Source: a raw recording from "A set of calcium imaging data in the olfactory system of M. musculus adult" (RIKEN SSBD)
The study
In vivo two-photon GCaMP imaging of the adult mouse olfactory system (sensory neuron cell bodies, their axon terminals in glomeruli, mitral/tufted cell dendrites and cell bodies), comparing activity during nasal airflow and during odors at several dilutions.

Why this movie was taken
It is one trial of a series that also includes odor trials such as benzaldehyde 1:2000. Here the stimulus is an increase in nasal airflow (rates unknown) under artificial sniffing, one cycle per 0.6 s (inferred). The tissue is olfactory bulb glomeruli, with signal inferred to be from mitral/tufted cell dendrites; GCaMP variant not recorded. Both panels show the same 509 x 24 µm strip, 0.66 µm per movie pixel. Top: gray fluorescence, lightly smoothed. Bottom: dF/F against the 36-41 s mean, 4 µm blur: black no change, red +30%, yellow +80%, white +150% or more, blue -25%, cyan -50%. The 264 frames, 0.106 s apart, each average 3 scans and cover 36.0-63.9 s of a 70 s recording. Stimulus times are not recorded; onset near 43 s is only inferred from sampled trials of the series, and the end is unknown. No motion or bleaching correction; detector offset not subtracted. The trial was not chosen for its content and may be uneventful.

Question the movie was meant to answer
Does fluorescence in this strip change when nasal airflow is increased, and if so where, when and in which direction?

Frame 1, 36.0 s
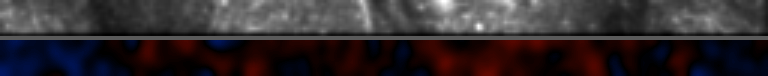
The strip crosses several glomeruli of the olfactory bulb, where axons of sensory neurons sharing one odorant receptor meet the apical dendritic tufts of mitral and tufted cells. Grainy, brighter patches are probably tuft neuropil from three or four glomeruli. The dimmer gaps between them fit interglomerular tissue or sparsely labelled glomeruli, and the thin bright process near mid-strip may be a dendrite along a border. GCaMP, inferred to be in mitral/tufted dendrites, brightens as calcium enters during synaptic excitation and spiking. Periglomerular and short-axon cells, unseen here, inhibit both terminals and tufts, so a glomerulus can also dim.

In other work, many mouse sensory neurons respond to air pressure as well as odorants, so airflow alone can drive some glomeruli. The coming increase in flow tests which glomeruli receive that drive, and whether their output dendrites are excited or suppressed.

For now the tufts are in their ongoing state under artificial sniffing. Calcium signal is slightly above the reference mean in the central glomeruli and slightly below it at one end of the strip, with small patches of both signs elsewhere. This frame belongs to the reference period, so these weak differences could be sniff-linked or spontaneous activity, slight movement or photon noise; one frame cannot separate them.

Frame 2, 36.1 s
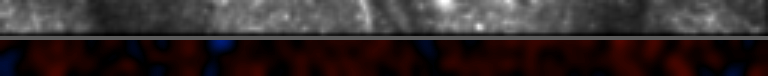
The glomeruli remain in their ongoing state, and no glomerulus stands out as newly active, but their tufts are already moving in different directions. Calcium signal in the end glomerulus that lay about 5% below the reference mean has risen by about 7% in 0.1 s, so its earlier dimness was not lasting suppression. The opposite end glomerulus rises by about 3%, while the central glomerulus, still slightly raised, begins to fall. For this moment the whole strip lies weakly above the mean.

Independent photon noise should largely cancel across a whole glomerulus, so these coordinated steps are more likely real change in the tissue or a common brightness shift. A common shift would not lower the central tufts while raising the end ones. One phase of the artificial sniff could do both if inhalation drives sensory axons into some glomeruli earlier than others. Slight tissue movement remains possible. A sniff-linked origin predicts a return about every 0.6 s, which one small step cannot show.

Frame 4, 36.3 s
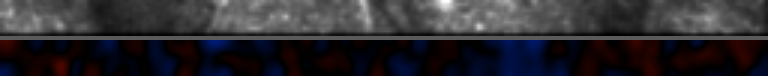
The tufts stay in their ongoing state, and the weak rise shared along the strip has given way to a staggered fall. The end glomerulus that was climbing reaches about 6% above the reference mean at 36.2 s and drops to about 1% within the next 0.1 s, and the opposite end rises and falls with it, less strongly. The central glomerulus falls throughout, from about 3% above the mean to 3% below, and its far flank next to the dim gap is now the lowest tissue in the strip.

The central tufts therefore pass their low point while the end tufts are just past their high point, as expected if each sniff reaches these glomeruli at different times. Changes this quick are possible for a fast GCaMP: for GCaMP6f a decay of about 150 ms has been reported in cortical neurons, and olfactory bulb output cells show sniff-locked signals with it (PMC7378796). The variant here is unknown. Inhibition could deepen the central dip, but a lull between sniffs is enough to explain it.

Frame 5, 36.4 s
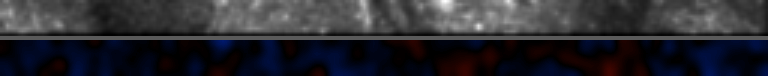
The tufts are still in their ongoing state, and the central glomerulus has turned upward again: its dimmer flank is back near the reference mean, with small spots above it, and its average rises from about 3% below the mean to just above. A dip that ends within 0.1 s is more simply a lull between sniffs than lasting periglomerular inhibition; if so, it should recur about one cycle later, near 36.9 s.

Both end glomeruli move the other way and now lie 2-3% below the mean, and the glomerulus before the bright process is also slightly low. The opposite directions argue against a common brightness change, and fit sensory input that reaches the central glomerulus earlier in each sniff than the end ones. Slight tissue movement is not excluded. No glomerulus shows a distinct response; this remains the baseline against which the airflow increase must be judged.

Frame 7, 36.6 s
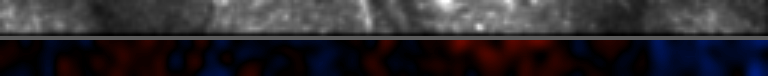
The tufts of the central glomerulus beyond the bright process now carry a small pulse of calcium. It began as patches at 36.4 s, reached about 5% above the reference mean at 36.5 s and persists, slightly weaker, at 36.6 s. The end glomerulus across the dim gap stays about 3-5% below the mean throughout, whereas the opposite end, equally low at 36.5 s, has just returned to the mean.

The central tufts were similarly raised at 36.0 s, about one sniff cycle ago, so weak sniff-locked drive is likely; it predicts another rise near 37.1-37.2 s. Both end glomeruli were up when the central one was down, near 36.2-36.3 s, and are low while it rises. Receptor-specific sensory input arriving at different times in the sniff would do this without inhibition between glomeruli, although inhibition could add to it. Because the signs are opposite, a slight focus change is a poorer explanation. The changes are small and precede the inferred airflow increase, so they belong to the ongoing sniff-driven state.

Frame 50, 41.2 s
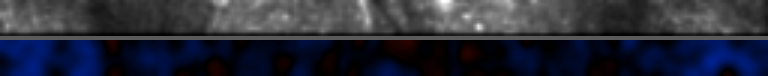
The glomeruli remain in their ongoing sniff-driven state, with the strip mostly slightly below the reference mean and both end glomeruli lowest, at about -7 to -8%. Over the last 0.6 s, calcium signal rose first in the tufts of the central glomerulus beyond the bright process (40.7-40.9 s, about +6%), then in the glomerulus before it (40.9-41.0 s, about +4%), and had faded by 41.1 s. The end glomeruli barely reached the mean in this cycle.

This order resembles the opening frames, when the central rise was followed by a wider one and then by dimmer end glomeruli. With a 0.6 s period the central rises at 36.5 and 40.8 s are seven cycles apart and in phase, which strengthens the case for sniff-locked drive, with glomeruli differing in timing. Slight movement locked to sniffing or breathing could give the same rhythm, but would hardly make neighbouring glomeruli peak at different moments.

The steady neuropil structure and the low signal show no airflow response yet.

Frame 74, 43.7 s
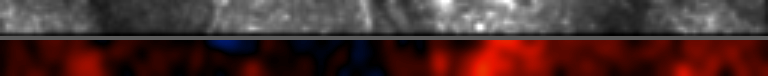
The tufts of the central glomerulus beyond the bright process are taking up calcium more strongly than in any earlier frame shown, making this the first plausible response to increased airflow. They were weakly raised at 43.1 s, fell slightly below the reference mean by 43.5 s, then rose through 43.6 s to about +30% in places at 43.7 s. That return fits the 0.6 s sniff, so the drive appears to strengthen at the usual phase.

Both end glomeruli, low at 43.1 and 43.6 s, have now risen above the mean, whereas the glomerulus before the process stays near it. Stronger flow probably excites pressure-sensitive sensory axons more, with glomeruli differing in sensitivity or timing. That unevenness and the steady neuropil structure argue against a uniform brightness change, but slight movement in depth remains possible.

The rise is only two frames old and the onset time is inferred; it should persist or recur near 44.3 s.

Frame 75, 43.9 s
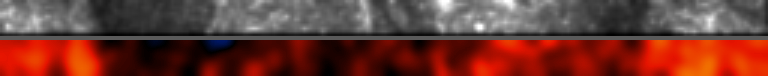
The tufts of both end glomeruli are now taking up calcium strongly, overtaking the central glomerulus that led at 43.7 s. In little more than 0.1 s their signal climbs from weakly raised to about +30-50%, and their neuropil brightens in place. The rise stops sharply at the edge of one end glomerulus, and the dim tissue beside it stays near the reference mean. That makes a shared brightness change unlikely and movement less so, and strengthens the airflow reading.

The central glomerulus has nearly levelled off at about +20%, gaining only a point or two while the end glomeruli gain about 25, and the one before the bright process gains weak patches. Glomeruli therefore differ in both timing and size of response. Sensory axons with different receptors probably differ in pressure sensitivity and latency, and local inhibition may limit the central tufts; neither is seen directly.

The end glomeruli lay lowest at 41.2 s, so the stronger drive has reversed their relative standing. Whether this is sustained or a single strong sniff response is still open.

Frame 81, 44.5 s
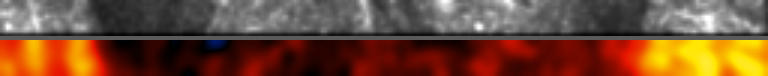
The tufts of both end glomeruli are now driven in repeated sniff-timed bursts on top of a sustained calcium elevation. They peak at 44.0-44.1 s, with the glomerulus beyond the central one reaching about +80% in places, fall only partway by 44.3 s, and climb again by 44.5 s. In that stronger glomerulus the second rise already covers more of the neuropil than the first. Calcium entering with each sniff probably arrives before the previous load, or the GCaMP signal reporting it, has decayed.

The central glomerulus loses most of its rise by 44.2 s, recovers at 44.3-44.4 s and is fading again at 44.5 s. This meets the predicted recurrence near 44.3 s, and it again leads the end glomeruli by one or two frames. Its input is probably weaker and earlier, perhaps cut short by local inhibition, which is unseen. The glomerulus before the bright process remains only weakly raised.

Repetition, distinct timing and sharp glomerular borders make movement an unlikely main cause.

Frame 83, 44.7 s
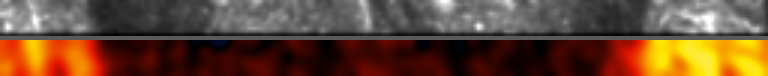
The tufts of both end glomeruli have reached the crest of a second sniff-timed burst, while the central glomerulus has already returned almost to its reference level. The stronger end glomerulus peaks at about 44.6 s, averaging about +80% and exceeding +100% in its brightest neuropil, and barely falls by 44.7 s. The weaker one crests with it at about +55% and is just starting to dim. This comes about 0.6 s after the first peaks at 44.0-44.1 s, which supports sniff-locked drive on a raised calcium level.

The central tufts drop from nearly +20% at 44.4 s to about +4%, and the weak patches in the glomerulus before the bright process fade too. If the same GCaMP fills all these tufts, slow indicator decay alone cannot easily explain the sustained end signals. Sensory input there probably lasts longer within each sniff, although larger calcium loads may also clear more slowly. The central pulse is several times its earlier sniff fluctuation, so its early timing is probably real; the next rise is expected near 44.9-45.0 s.

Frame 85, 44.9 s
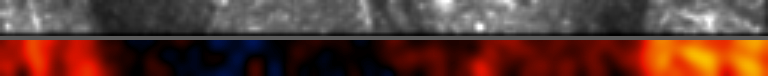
The glomeruli are moving into the next sniff cycle in their usual order: the central tufts take up calcium again while both end glomeruli are still clearing the previous load. The central rise begins in patches at 44.8 s and covers more of the neuropil by 44.9 s, averaging about +12% and reaching nearly +30% in one spot. It arrives when predicted, about 0.6 s after the last, so sniff-locked early input to this glomerulus is now better supported. Opposite changes in neighbouring glomeruli also argue against a shared brightness change.

The end glomeruli dim over the same two frames, but the stronger one keeps more than half its rise, so the next burst should again start from raised calcium, near 45.1-45.2 s.

The glomerulus before the bright process has fallen back to its reference level, with patches slightly below it on the flank by the dim tissue. It pulsed to about +12% at 44.0 s and +10% at 44.6 s, in step with the end glomeruli, so this is probably the low phase of its own small sniff response. Inhibition from the driven glomeruli need not be invoked.

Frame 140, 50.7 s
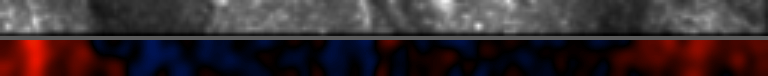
The glomeruli still follow the sniff-timed order, but the large sustained response has mostly faded. Crests in both end glomeruli roughly halved within about 3-4 s of the peak. At the matching phase near 50.3 s, the tufts of the end glomerulus beyond the central one, which led at 44.9 s, fall to about +5% instead of holding more than +50%. The opposite end keeps about +11% there and crests slightly higher in this cycle, averaging about +22% against +16%. That ranking varies from sniff to sniff: the first was higher at 49.4 s, the second at 50.0 s. Both crest near 50.5-50.6 s and are fading at 50.7 s, after the central tufts rise at 50.3-50.4 s.

The central pulses have hardly shrunk since 45 s, still cresting near +13%. Such selective loss argues against bleaching or a shared focus change. Airflow may have dropped, or sensory axons may have adapted or been presynaptically inhibited under continued flow. The undiminished central pulses make a large drop in flow less likely. The end crests still exceed their earlier baseline, so drive remains.

Patches slightly below the mean before the bright process also cover the dim tissue and come and go, so they do not establish inhibition.

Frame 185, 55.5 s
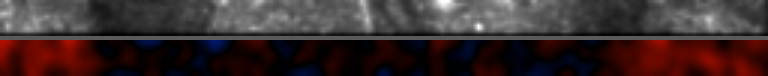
The tufts now respond as discrete sniff-timed pulses, with almost no sustained calcium elevation left between them. Both end glomeruli drop to about the reference mean at 55.1 s, as they have done in many of the troughs since about 52.7 s. They refill at 55.2-55.3 s, crest near +18% on average by 55.4 s, about +25% in their brightest parts, and fade at 55.5 s. The central tufts lead at 55.1-55.2 s, cresting near +12%, about as strongly as before.

Sensory input is probably now brief enough for dendritic calcium to clear between sniffs, through adaptation, presynaptic inhibition or reduced flow. Central drive has changed least and its crests are still about twice their baseline size, so airflow has probably not yet returned to its starting rate. The end crests also remain above the baseline ones.

The end signals fall within about 0.2 s, cycle after cycle, so both dendritic calcium and the indicator can follow the sniff. The weak dip before the bright process again includes the dim tissue and comes at the low phase of the sniff, so it does not establish inhibition.

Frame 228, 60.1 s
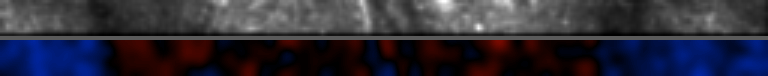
The tufts of both end glomeruli have gone from pulsed excitation to calcium below their pre-stimulus level. Their last clear pulse crests at 55.9 s, the next is nearly absent, and from about 57 s both settle roughly 7-18% under the reference mean, about 20-25% in the deepest patches. Sniff-timed lifts persist, as at 59.6 and 60.1 s, but at little more than half their baseline size. Central tufts still rise at 59.4 and 59.9-60.0 s, now with crests of about 4-8%, near baseline, so sniffing has not stopped. Airflow has probably dropped back at about 56 s, leaving an after-state in the most strongly driven glomeruli. Adapted sensory axons, or lasting presynaptic or periglomerular inhibition, could hold input below its ordinary sniff-driven level; these frames cannot separate them.

The dim tissue between one end glomerulus and the glomerulus before the bright process rose by about 11% at 59.6 s and is weaker by 60.1 s. It is probably a dim glomerulus of its own, because benzaldehyde drives this same patch strongly, up to the same borders, in another trial of the strip. Release from lateral inhibition is a guess. The end glomeruli drop within about a second while the central baseline holds, which argues against bleaching or slow drift.

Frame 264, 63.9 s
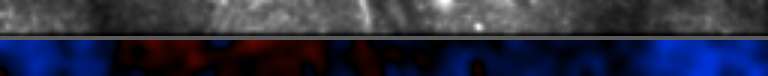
The tufts of both end glomeruli are still held below their pre-stimulus calcium level almost 4 s later, so this is a lasting after-state rather than a brief undershoot. They sit roughly 8-17% under the reference mean with little recovery, lift only shallowly at 63.7 s and sink again by 63.9 s. The central tufts still rise just before them, at 63.5-63.7 s, then fade to slightly below the mean. That order keeps the 0.6 s rhythm, so sniff-driven input probably continues. Adapted sensory axons or prolonged inhibition remain candidates. A level that appeared quickly and then stayed flat, without matching loss in the central glomerulus, leaves little room for slow depth drift or bleaching as the main cause.

The dim tissue pulsed to about +12% at 61.5 s and +9% near 63.1 s, and has now subsided to about +2-4%. The glomerulus before the bright process rises weakly at some of the same sniffs, but its pulses differ in size from those of its neighbour, so two glomeruli with similar timing remain the better reading.

Overall, this trial shows glomerulus-specific excitation from about 43.7 s, then decline and suppression in the same glomeruli, not yet recovered; linking either to the airflow change rests on inferred timing.

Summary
In each glomerulus, sensory axons sharing one odorant receptor excite mitral and tufted tufts, and GCaMP, inferred to be in those tufts, brightens as calcium enters. From 36 to about 43 s the tufts already pulse with the 0.6 s sniff, by about 4-6% in the central and end glomeruli. The central glomerulus rises first, at 43.7 s. Both end glomeruli overtake it by 43.9 s, and the one beyond the central glomerulus averages about +80% at 44.6 s. Their calcium rises in sniff-timed bursts on a sustained elevation. The crests decay with a time constant of about 3 s toward smaller pulses, with little elevation between them by about 53-55 s.

The last end-glomerulus pulse crests at 55.9 s. Both end glomeruli fall below the reference mean at about 56.3 s and stay there to 63.9 s, while central crests shrink back toward baseline size. Airflow probably dropped near 56 s; a benzaldehyde trial of the same strip begins and ends at nearly the same times. If so, the fade happened under continued flow, favouring adaptation or presynaptic inhibition. Continued central pulses show that sniffing went on.

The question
Yes, fluorescence changes, but the movie answers only partly, because the link to airflow rests on an inferred onset near 43 s. Both end glomeruli rise strongly from 43.7-43.9 s, peak at 44.6 s at about +55% and +80%, decline in sniff-timed pulses and lie about 7-18% below the reference from 57 s. The central glomerulus jumps to about +20%, then keeps crests near +12%, about twice baseline, until about 56 s. The glomerulus before the bright process rises briefly by about 12%. The dim tissue beside it, probably a dim glomerulus, hardly responds but brightens by up to about 12% after 59 s.

Sharp borders and opposite signs make a shared brightness change unlikely. The late loss appears within about a second and stays flat, its sniff pulses are little more than half their baseline size, and central tissue does not dim, so bleaching or drift is unlikely to be its main cause. A small depth shift cannot be measured, and one trial shows no repeatability.

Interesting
1. The central glomerulus leads the end glomeruli by about 0.17-0.20 s, usually two frames, before, during and after the response, although it responds less. Its sensory axons may have a lower pressure threshold, inhibition may cut its input short, or its signal may come more from tufted cells, which peak earlier in the sniff than mitral cells in other work (PMC7378796). Confidence is high for the order and low for the cause. Faster line scans, cell-type-specific labelling and GABA receptor block would test this.

2. The strongest responders later stay below baseline for more than 7 s with weakened sniff pulses. Adapted axons or lasting presynaptic inhibition could hold down ordinary sniff-driven input. After prolonged odor, glomerular habituation was traced mainly to the sensory neurons rather than their terminals (PMC4585128), but airflow may differ. Confidence is fairly high that the loss is real and low for the mechanism. Imaging axon terminals with and without a GABA-B blocker would help separate these.

3. Odor and airflow sort the same glomeruli differently. In the benzaldehyde trial the dim glomerulus rises by about 40-50% and the central one falls below its reference and loses most of its sniff pulses, whereas airflow barely moves the first and excites the second. Pressure sensitivity and odor tuning may therefore be partly independent. Confidence is moderate, from one trial of each. Interleaved trials at several flow rates and odor doses would test this.

